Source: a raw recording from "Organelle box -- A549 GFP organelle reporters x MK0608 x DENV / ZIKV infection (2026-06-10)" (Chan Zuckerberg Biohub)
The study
Live human lung adenocarcinoma A549 cells carrying one GFP organelle marker and one mCherry virus reporter are filmed with or without virus, and with MK-0608 (an inhibitor of viral genome replication) or its solvent DMSO.

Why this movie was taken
It is one of 16 fields of the Zika virus plus 30 µM MK-0608 condition; the other conditions with this marker are Zika with DMSO and uninfected with either treatment. Top left: GFP-G3BP1, a stress granule marker (maximum projection, possibly not the cells' full depth). Top right: label-free phase, one plane. Bottom left: mCherry pAL17, a ZIKV translocation sensor; from general knowledge, not the record, such sensors sit in the endoplasmic reticulum and move to the nucleus when cut by the viral protease. Bottom right: merge, GFP green, mCherry magenta. Spinning-disk confocal, 0.352 µm per pixel; 4 frames at 0, 6, 12 and 18 h after the first. Filming began a few hours after virus was added; exact delay and dose not given. Gamma 0.7, fixed contrast; bright parts can saturate; no bleaching, drift or focus correction. Events between frames are unseen.

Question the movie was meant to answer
In cells given Zika virus and MK-0608, do the distributions of G3BP1 and the virus sensor, or the cells' appearance, change over 18 h, and in which cells?

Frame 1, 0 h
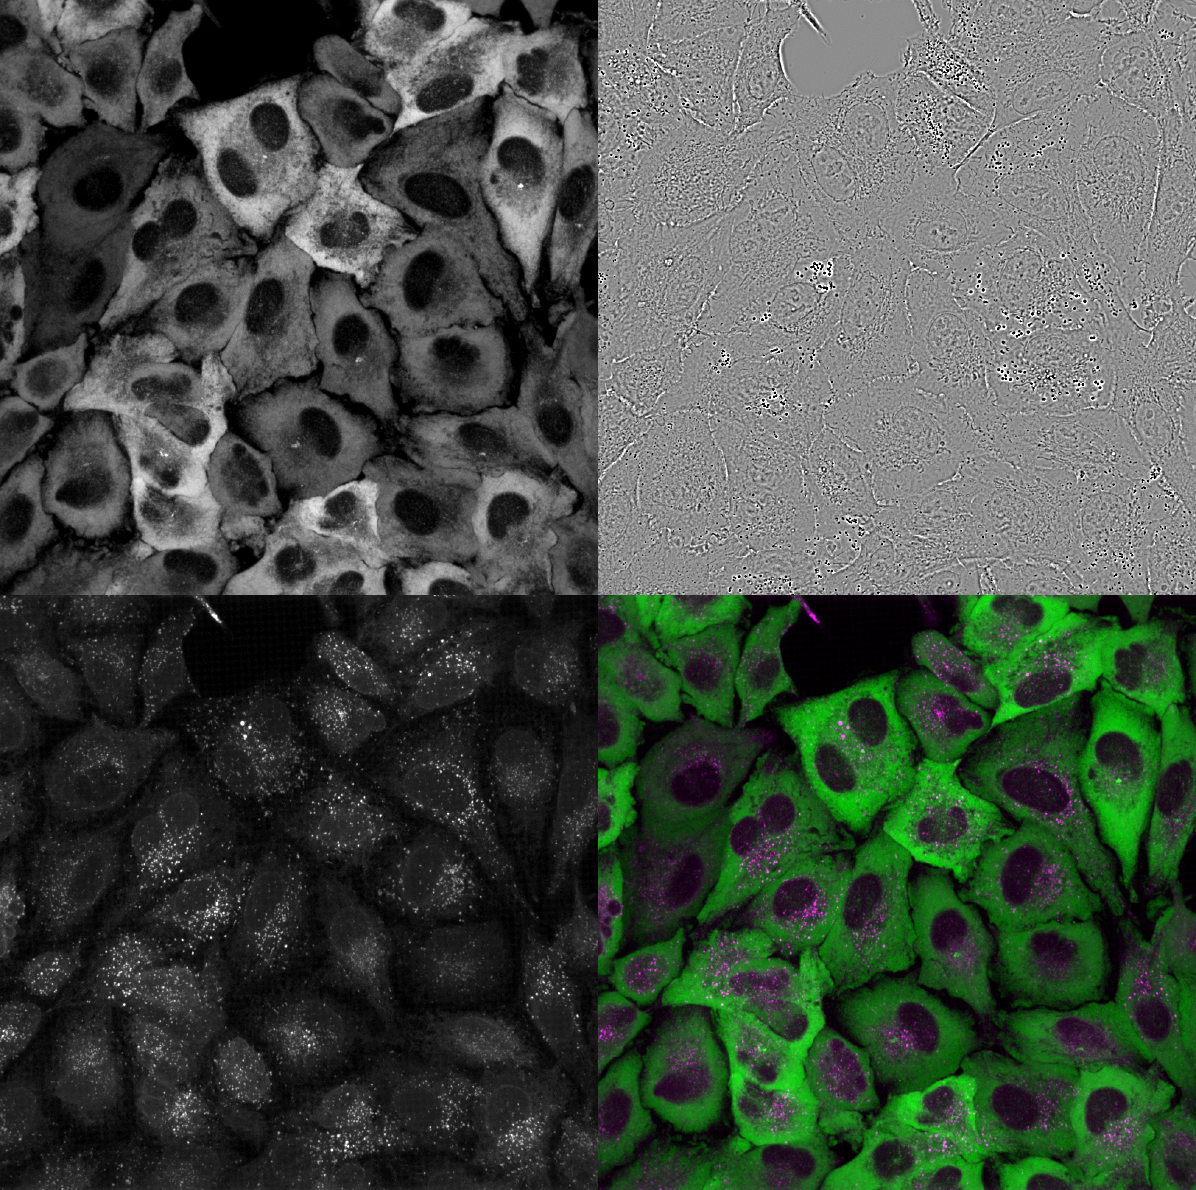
These A549 lung epithelial cells show little sign of a stress granule response at the start. G3BP1 is a cytosolic RNA-binding protein; when translation initiation stalls, for instance after PKR senses viral double-stranded RNA, it condenses with untranslated mRNA into granules. Here it spreads evenly through the cytoplasm and is largely excluded from nuclei, and only a few cells hold one or two small bright spots beside the nucleus, too sparse to read as a general response. Its level differs severalfold between neighbours, probably reflecting unequal transgene expression.

Zika virus translates its polyprotein at the endoplasmic reticulum, where NS2B-NS3 protease should cut the sensor and release mCherry to the nucleus. No nucleus stands out as filled with mCherry; the sensor forms a weak haze plus many puncta clustered near nuclei, possibly mCherry accumulated in lysosomes, which would not itself indicate cleavage. Phase shows a flat, spread, nearly confluent layer with one gap; some cells carry refractile granules, perhaps lipid droplets or vesicles.

MK-0608, a nucleoside analogue, should block viral RNA synthesis but not entry or translation of incoming genomes. The test is whether protease activity and stress stay low; this frame cannot tell which cells took up virus.

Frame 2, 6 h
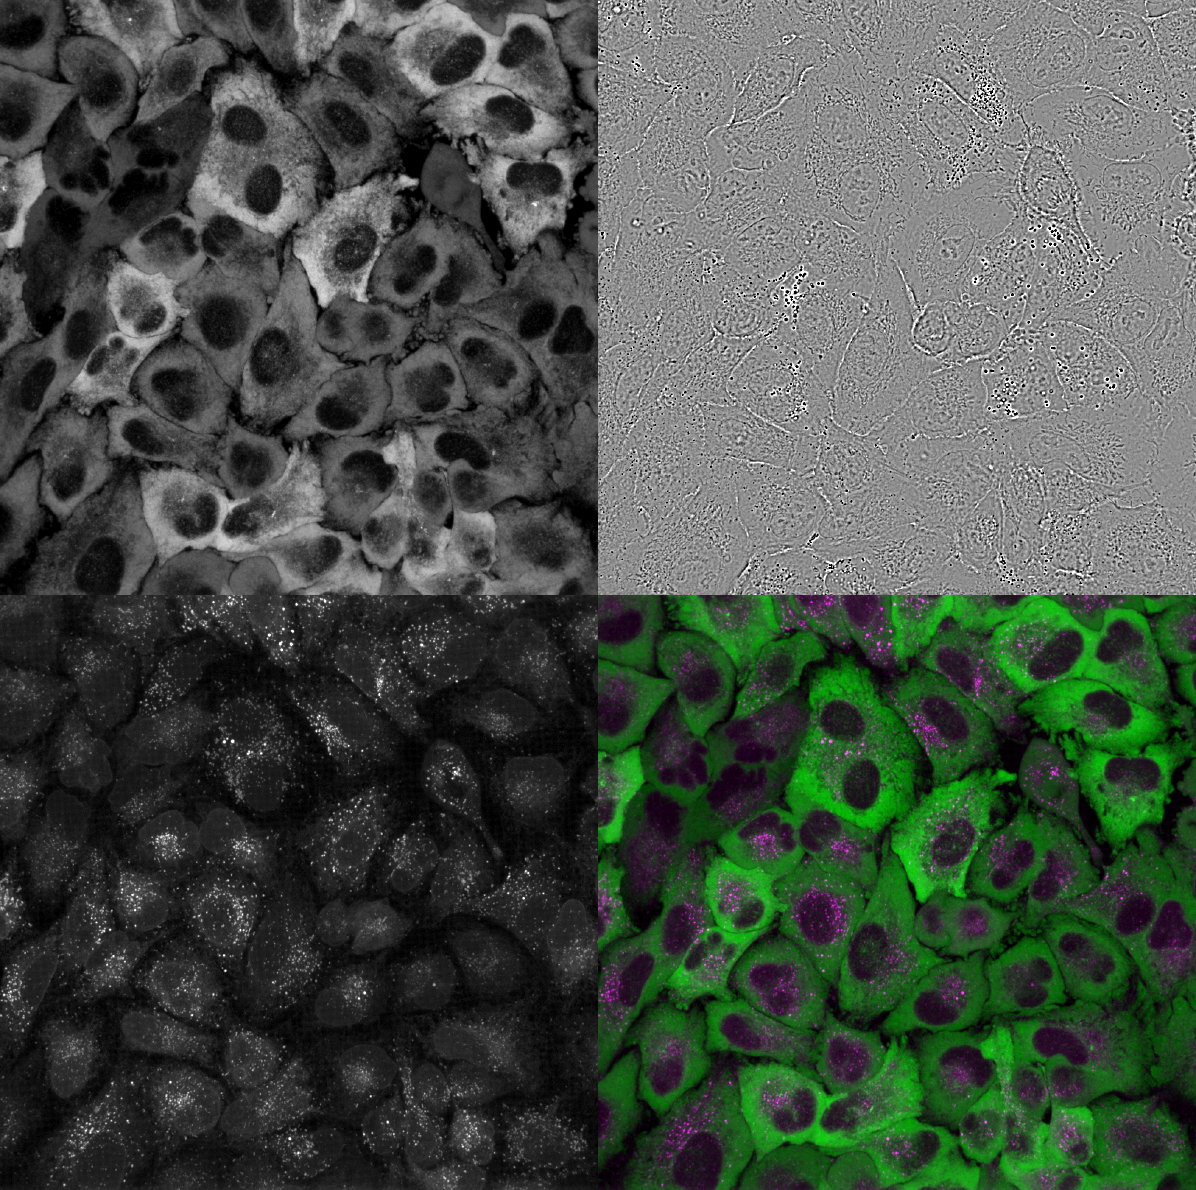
The layer keeps growing and rearranging, with no clear sign that viral protease or a stress response has switched on. Cells have filled the large gap, and more, smaller cells now share the field. One low-G3BP1 cell has rounded up into a thick teardrop beside a small gap and is probably in mitosis: G3BP1 spreads through the whole cell with no dark nucleus, as if the nuclear envelope had opened, sensor puncta surround a clear centre, and phase shows short rods there that could be chromosomes. Elsewhere two small, thick-edged cells lie pressed together like fresh daughters. So proliferation probably helps the crowding, alongside migration.

G3BP1 stays diffuse and outside interphase nuclei, with only rare small spots, so these cells show no widespread translation arrest of the kind that builds stress granules. Sensor puncta still cluster near nuclei, and no nucleus has clearly filled with mCherry. The strongly G3BP1-expressing binucleate cell still holds large puncta between its nuclei, which fits long-lived, lysosome-like stores.

Two weakly expressing neighbours have multilobed nuclei, perhaps from faulty division. Blocked replication would fit all this, but so would little infection or too early a time.

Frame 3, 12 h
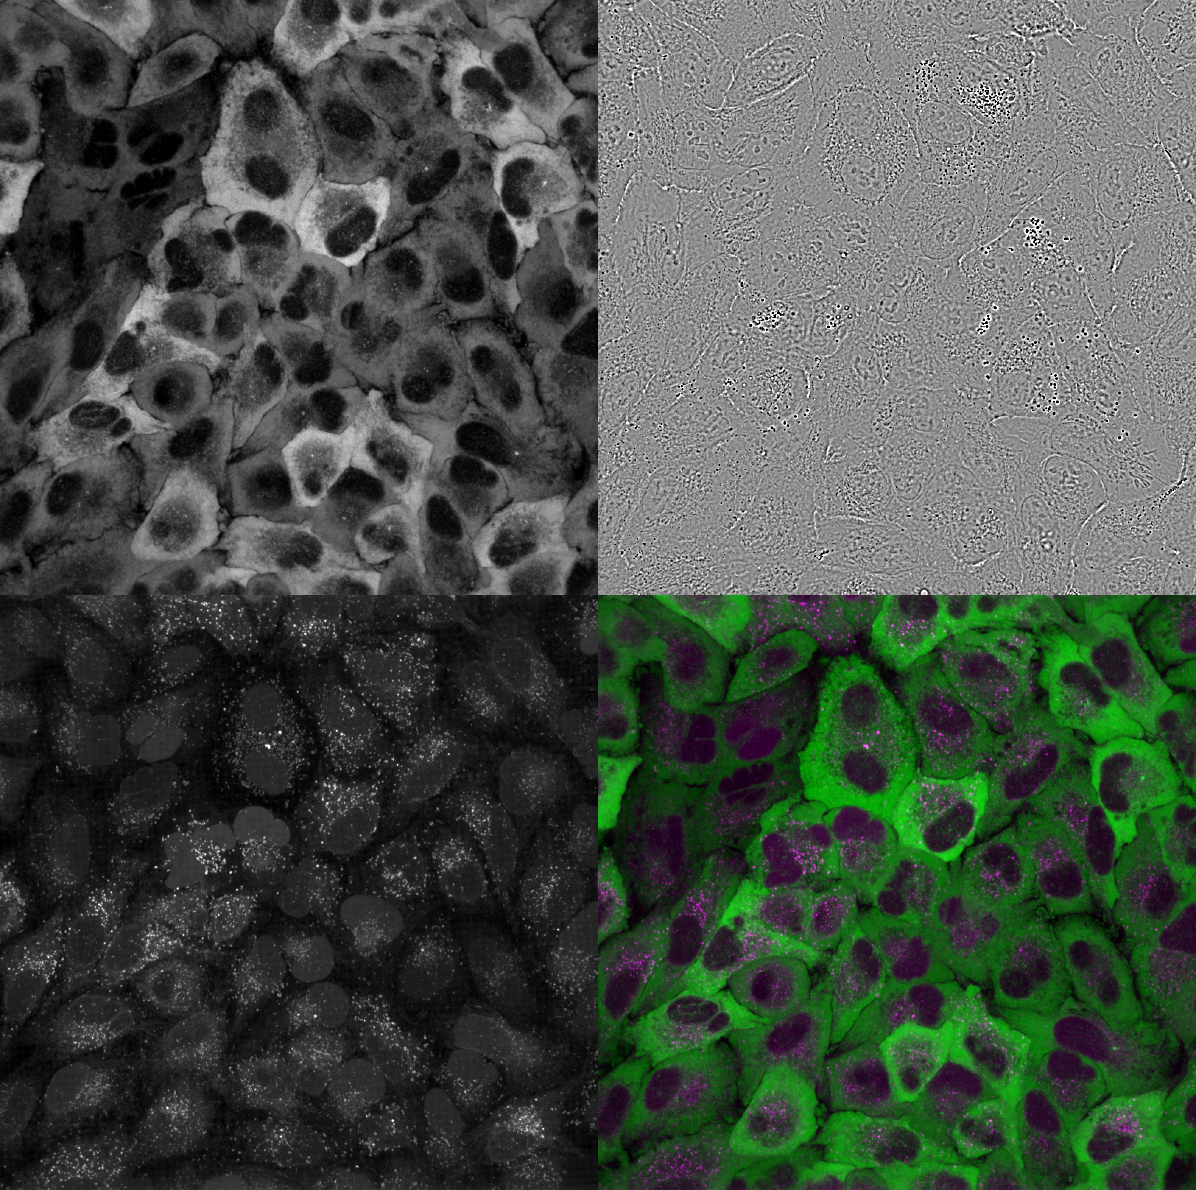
The clearest change is that mCherry now fills the nuclei of a minority of cells. About a fifth of measurable nuclei exceed twice their cytoplasm, including lobed ones and both nuclei of the strongly expressing binucleate cell, where nuclear signal has risen about 1.7-fold since 6 h while the cytoplasm did not brighten. Two adjoining cells with notched nuclei are the brightest. This is the direction expected if NS2B-NS3 has cut an ER-anchored sensor, as similar reporters do in dengue-infected cells (PMC12336820). Uninfected fields, with drug or DMSO, show no such filling at this time (4-7% of nuclei), and the Zika-DMSO field shows more (over half), so general release or a focus shift is an unlikely explanation. Infection with incomplete inhibition, or protein made from incoming genomes, fits better. Perinuclear puncta persist, so the sensor has not been emptied from that pool.

G3BP1 stays diffuse, with only small isolated spots, so sensor relocation comes without a general stress granule response. Cells have closed the remaining small gap and pack with smoother, polygonal borders. Where the rounded teardrop cell stood there are now flat cells with dark interphase nuclei; if it was dividing these could include its daughters, but identity cannot be followed across 6 h.

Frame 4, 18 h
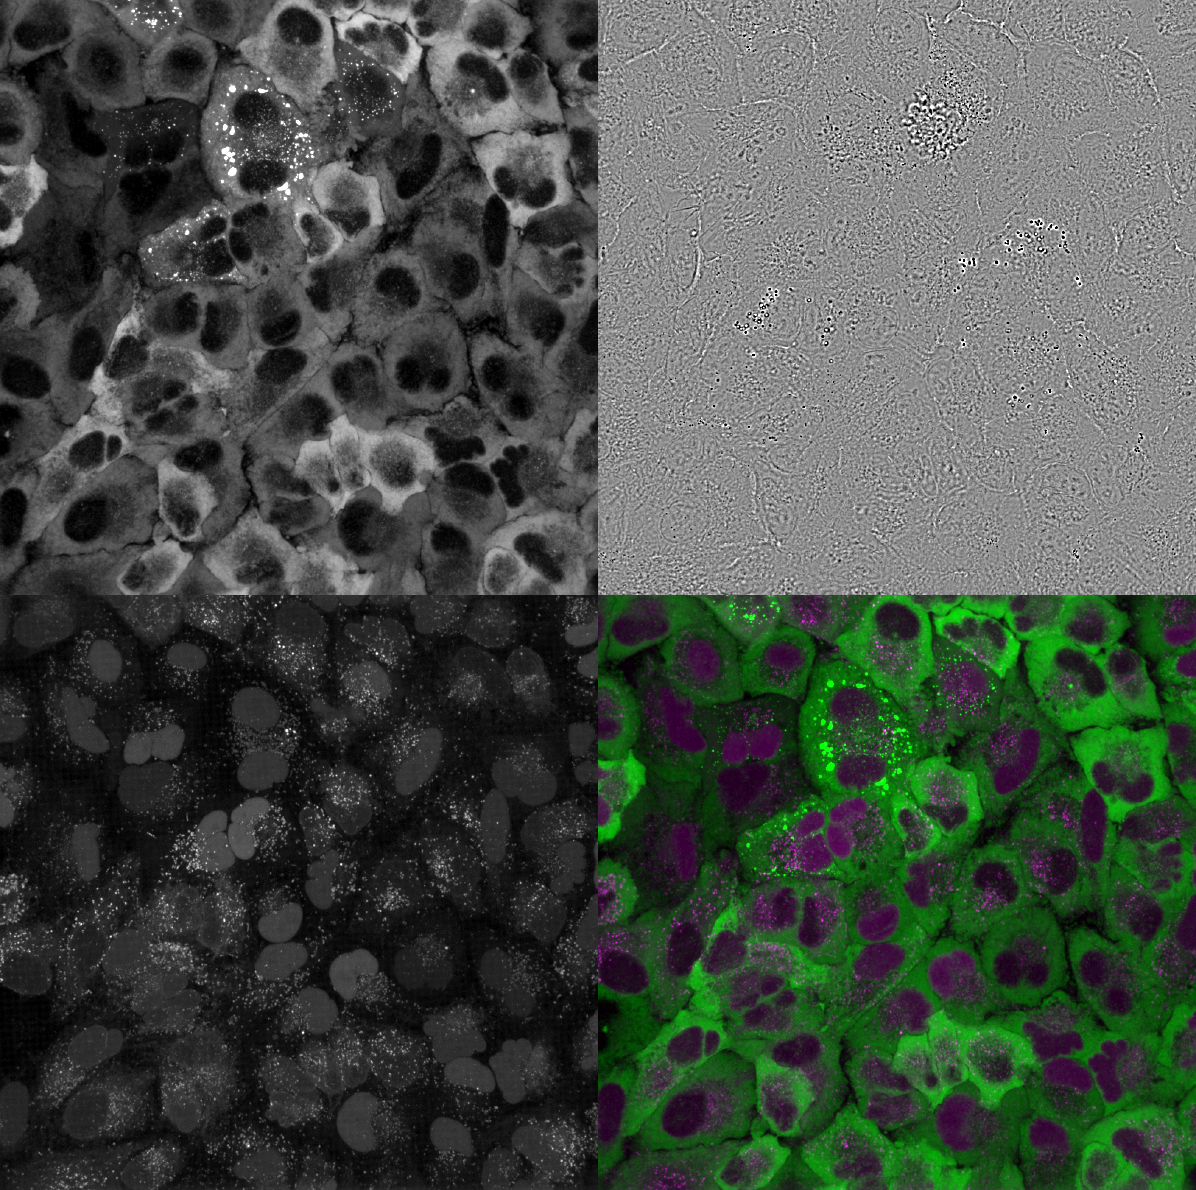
A minority of cells has now switched on a stress granule response. In about five cells, four of them neighbours, G3BP1 has condensed into many cytoplasmic granules. The strongly expressing binucleate cell, diffuse at 12 h, holds the largest, and G3BP1 between them has fallen to roughly half, which fits recruitment from the cytosol. A weakly expressing neighbour makes only small ones, while equally bright cells elsewhere stay smooth. Expression probably affects granule size, but it does not explain who responds.

The sensor's nuclear signal is now much clearer: about 40% of measurable nuclei exceed twice their cytoplasm, against about 5% in uninfected fields. All four clustered granule-bearing cells have mCherry-filled nuclei, and at least two of them, the binucleate cell and a lobed-nucleus neighbour, already did at 12 h, before granules. Yet some equally bright nuclei belong to cells without granules, so sensor cleavage does not oblige a cell to form them. The cluster could be a local focus where replication escaped MK-0608 and double-stranded RNA activated PKR. Uninfected fields with or without drug form no such granules, which makes infection the likelier trigger, though PKR itself is not reported.

Coarse vesicles now crowd between the binucleate cell and a granule-bearing neighbour, over a dim, blebby sliver of cytoplasm that may be a dying cell; the layer otherwise stays intact.

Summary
A Zika-infected cell should cut the sensor at the endoplasmic reticulum with NS2B-NS3, sending mCherry to the nucleus. Double-stranded RNA can activate PKR, stall translation and condense G3BP1 into stress granules. MK-0608 should limit both by blocking viral RNA synthesis.

At 0 and 6 h, A549 cells kept G3BP1 diffuse in the cytoplasm, apart from rare spots that uninfected cells share, and no nucleus clearly filled with mCherry. Sensor puncta clustered near nuclei, possibly in lysosomes. The layer closed its gaps between 0 and 12 h and became more crowded; a probable mitotic cell and a pair like fresh daughters at 6 h support some division.

At 12 h, mCherry filled about a fifth of nuclei while G3BP1 stayed diffuse. At 18 h about 40% were filled, and about five cells, four of them neighbours, carried many G3BP1 granules. Two of these had mCherry-filled nuclei at 12 h and made granules only later. Most cells stayed attached and free of granules. In this field, then, sensor relocation came before, and was far more widespread than, granule formation.

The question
Largely answered for this field. Both distributions change despite MK-0608: the sensor gains nuclear signal in a growing share of cells (12 h, stronger at 18 h), and G3BP1 condenses in a local minority (18 h only). All four clustered granule-bearing cells have mCherry-filled nuclei, but many filled nuclei lie in cells without granules. Cells crowd and become polygonal; one clump of coarse vesicles at 18 h is the main abnormality.

Comparison fields point to infection. One uninfected field with drug and one with DMSO never show filled nuclei above a baseline of 4-11%, or granule-filled cells. In one Zika-DMSO field granules appear in a few cells by 6 h, and by 12 h over half of nuclei are filled and many cells carry granules. MK-0608 therefore probably delays and weakens the response without abolishing it. Fields of the drug-treated well vary: at 18 h one other field had few filled nuclei and no granules, another had half filled and several granule cells, with granules in two cells from 6 h. With one field per control and no direct viral stain, the size of the drug effect and the identity of infected cells remain uncertain.

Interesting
1. The coarse vesicles at 18 h lie between two granule-bearing cells, over a dim, blebby sliver of cytoplasm, in a region with a granule-rich cell since 0 h. Similar clumps occur in the Zika-DMSO field at 12 and 18 h, so virus-linked death or vacuolation is plausible; Zika causes vacuolation in neural progenitors (PMC9555206). Confidence in the position is good, in the cause low. Test with lysosome, lipid and ER dyes, a death marker and viral RNA staining.

2. Lobed or notched nuclei are common, some with sensor puncta in the notch, but they are not a sign of infection by themselves: they occur from 0 h and in uninfected cells with either treatment, at overlapping frequencies. Faulty division or line-specific nuclear shape is the simpler reading; extra indentation by replication compartments is possible but not shown. Score nuclear shape in all fields and stain for NS3 or double-stranded RNA.

3. Granules form in only some sensor-positive cells, and those cluster. In Huh7 cells about 10% of Zika-infected cells had granules at 24 h, and the virus suppressed induced ones (PMC6613768), so sparse granules need not mean sparse infection. Clustering could mean local spread, shared lineage or shared stress; confidence is moderate that they cluster here, low on cause. Test all 16 fields against random placement, film more often, stain double-stranded RNA and phosphorylated eIF2α, and knock out PKR.

